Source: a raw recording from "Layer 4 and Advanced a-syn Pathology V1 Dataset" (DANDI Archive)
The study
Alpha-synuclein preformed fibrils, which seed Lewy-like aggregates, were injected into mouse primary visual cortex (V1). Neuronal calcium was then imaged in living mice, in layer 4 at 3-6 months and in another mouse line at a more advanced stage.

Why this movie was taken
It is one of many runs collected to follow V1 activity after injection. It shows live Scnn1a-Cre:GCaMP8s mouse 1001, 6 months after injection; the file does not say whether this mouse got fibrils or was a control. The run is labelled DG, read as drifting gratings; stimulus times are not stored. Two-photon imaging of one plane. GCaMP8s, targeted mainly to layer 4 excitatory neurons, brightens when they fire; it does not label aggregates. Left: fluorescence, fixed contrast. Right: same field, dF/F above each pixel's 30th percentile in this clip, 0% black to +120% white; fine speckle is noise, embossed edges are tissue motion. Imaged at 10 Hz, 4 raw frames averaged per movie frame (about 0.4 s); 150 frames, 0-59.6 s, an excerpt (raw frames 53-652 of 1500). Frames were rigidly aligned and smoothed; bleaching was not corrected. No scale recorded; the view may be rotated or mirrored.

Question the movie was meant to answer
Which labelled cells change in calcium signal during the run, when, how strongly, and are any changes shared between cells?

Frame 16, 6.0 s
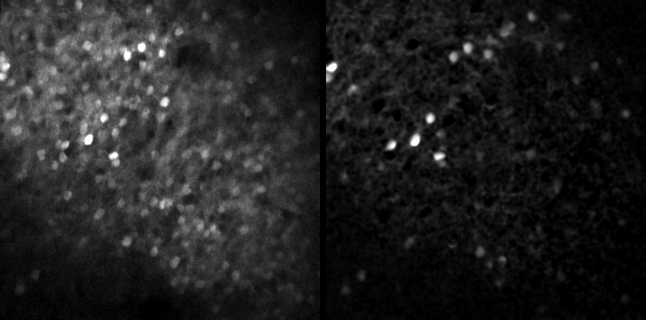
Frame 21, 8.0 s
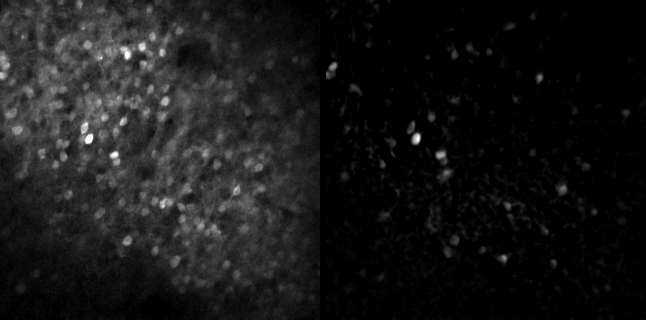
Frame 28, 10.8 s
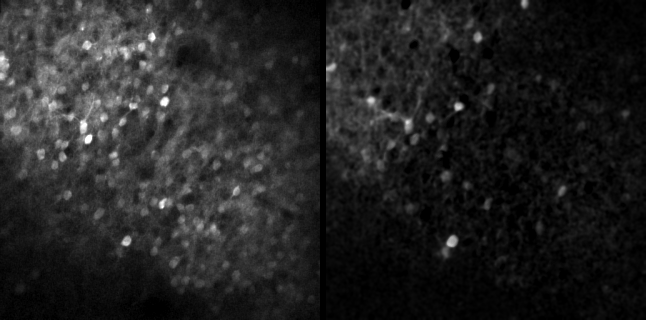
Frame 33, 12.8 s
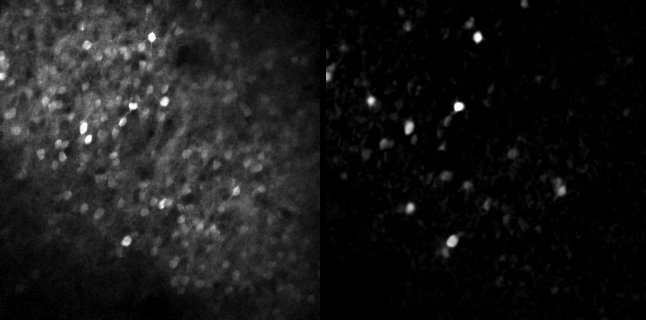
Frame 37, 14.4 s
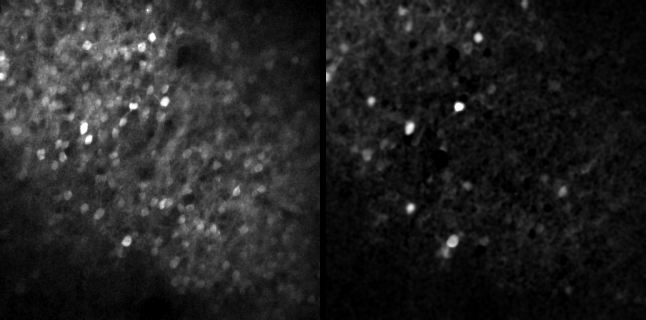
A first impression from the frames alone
Two sets of neurons appear to trade places, with the first set returning after each large movement. The notes treat turnover as staggered single cells, but the contact sheets suggest two alternating sets. The central neuron, the touching pair and the upper-cluster neuron that dominates from 32 s are all raised at 6.0-6.8 s, just after the first movement. The upper-cluster neuron then becomes a dark hole in most bright-neuropil frames from 10.8 to 30.0 s, and the pair is a hole in many frames from 14.4 to 30.4 s, meaning both are below their own baselines. The upper-cluster neuron and one pair member reappear at 31.2 s, after the second movement, and stay raised for much of the rest. The lower-edge neuron shows nearly the opposite schedule: high at 0-4.4 s, weak at 6-8.4 s, raised at 10-23 s, quiet around 32-50 s, raised again from about 54 s. The mid-band soma and the soma touching the central neuron belong mainly to the middle period. This could be competing ensembles or a network state reset by movement or arousal. A depth step that swaps which cells are in focus is a strong alternative. Overlap at 54-57 s, when the pair and the lower-edge neuron are both bright, argues against a single rigid two-plane switch.

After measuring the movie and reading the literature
Two cell groups swap once, not after movements
In one minute of imaging in a mouse's visual cortex, 18 of 68 active cells were brighter early and 10 brighter late, in a gradual exchange around a brief tissue jolt; only 2 of those 10 late cells were clearly bright after an earlier jolt, so a group that returns after each movement is not shown.

The part of the idea that matters most, a set of neurons returning after each large movement, is not supported. Of 10 cells that dominate the later half-minute, only 2 were clearly bright after the first jolt, 2 were already high before it, and the activity patterns after the two jolts are unrelated (r = -0.02). Six of the 10 did rise across the first jolt, and 7 of 68 cells rose at both jolts where about 3 were expected, but that excess comes and goes with the choice of window (p 0.001 to 0.396). The test that would settle it, more movements in the remaining raw frames with running and pupil records, cannot be run here.

What is seen is an exchange between two groups. A touching pair and an upper-cluster neuron oppose a lower-edge cell, a soma with a process and the soma touching the central neuron (r = -0.35 to -0.86). The central neuron belongs to neither and is saturated on the display. Among 68 active cells, 18 are higher at 11-28 s and 10 at 33-52 s. Strong opposition exceeds two kinds of slow-trace control, also without saturated cells. The exchange is smeared over about 24-34 s, and the sharpest boundary in the clip is at 10 s, where motion is small.

Could imaging produce it? Averaging four raw frames cannot create 20 s plateaus, and contrast clipping affects only the brightest cells. The 60 s excerpt matters: it contains one good exchange, and each cell's baseline is set by its own time spent bright, which exaggerates 'dark holes'. One plane without a z-stack leaves focus open. Outlines stay fixed and two neighbours brighten at different times. Background texture differs mainly beside the active cells, by 3.3 times the within-block level and 1.19 times far away, as leaked light would. But distant texture still follows the cells somewhat, and dim-level changes between blocks (26 of 180) barely exceed those within the early block (19 of 180). Around the first jolt, 48 of 180 change.

Opposed groups appear in 2 of 5 other movies by one score, one of them from this mouse, and in 1 or 0 of 5 by another, depending on the control.

No paper accompanies the record and none was found. The nearest opened paper, PMC11015011, describes opposed activated and inactivated cells in visual cortex; only the slow, staggered form seen once here is left. Cause is untested: competition, grating choice, arousal and fibril treatment cannot be separated. I commit to slow, staggered turnover with one net exchange, about 60% likely.

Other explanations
(1) Small lasting depth or tilt change after movement: about 22%. FOR: pixels outside every ROI show epoch blocks; three components of them explain 73-90% of the six cells (shifted-null 95% 64-79%) and abolish the opposition. Right-side pixels, far from the named cells, still explain 49-72% (null 95% 58-69%), above the limit for some cells, and reduce the opposition. Even beyond 80 px the block difference is 1.19x the within-block one. For the first movement 48 of 180 floors change (short windows), and 0-4 s is its own static block. AGAINST: the difference falls from 3.3x beside the cells to 1.19x far away; right-side similarity is 0.947 between and 0.951/0.952 within blocks, as leaked light or dendrites would give; with right-side pixels regressed out, opposition partly survives (down to -0.63).
(2) Movement/arousal reset recruiting a repeatable set: about 8%. FOR: population change at the 98th and 86th percentile at the two events; a 7-of-68 core in some windows. AGAINST: 2 of 10 late cells up after the first movement; r = -0.02; some changes precede movement; weak relation elsewhere.
(3) Different gratings driving differently tuned cells: about 8%; stimulus times absent.
(4) Bleaching, saturation, splicing: about 2%; changes go both ways and survive dropping saturated ROIs.

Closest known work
Nearest: PMC11015011 (opened, passages): mouse visual cortex ensembles with co-active 'onsemble' and inactivated 'offsemble' cells, inactivation stronger during running. Same: opposed groups. Differs: fast, stimulus-linked, many repeats. Left as new here: only the tens-of-seconds, staggered exchange in layer 4-targeted cells, seen well once.
PMC8376248 (opened, passages): V1 neurons positively and negatively correlated with locomotion. Differs: layer 2/3, measured behaviour, ensembles over weeks.
PMC5030095 (opened, passages): layer 4 and 2/3 excitatory locomotion responses are diverse and context-dependent. Differs: measured running, no exchange of sets.
PMC7318612 (opened, passages): axial shifts of several microns in V1 during locomotion create false signals in boutons. Bears on the depth rival.
PMC8643497 (opened, passages): fibril-seeded mice, layer 2/3 somatosensory cortex, more activity and whisking-linked synchrony. Differs: area, layer; no alternating sets in the passages read.

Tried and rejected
Regressing out 'static pixel' components removed the opposition, which first looked like proof of a depth artefact; shifted controls also fit well and the differences concentrate beside the cells, so the test cannot separate depth from leaked activity. A quiet-cell floor test (70 ROIs) was dropped as circular; all-ROI floors replaced it, and they too are only weakly informative. In a check pairA and pairB landed on the same ROI; pairB correlations come from a check. The -0.81 block correlation is inflated by mean-centring, so the circular-shift contrast is used. Duplicate ROIs, saturation and a second null were checked late: the grouping survived, but the excess of opposed pairs in rec_16238843 did not exceed the phase-randomised limit. Early and late sets were defined on the same data that show them opposed.

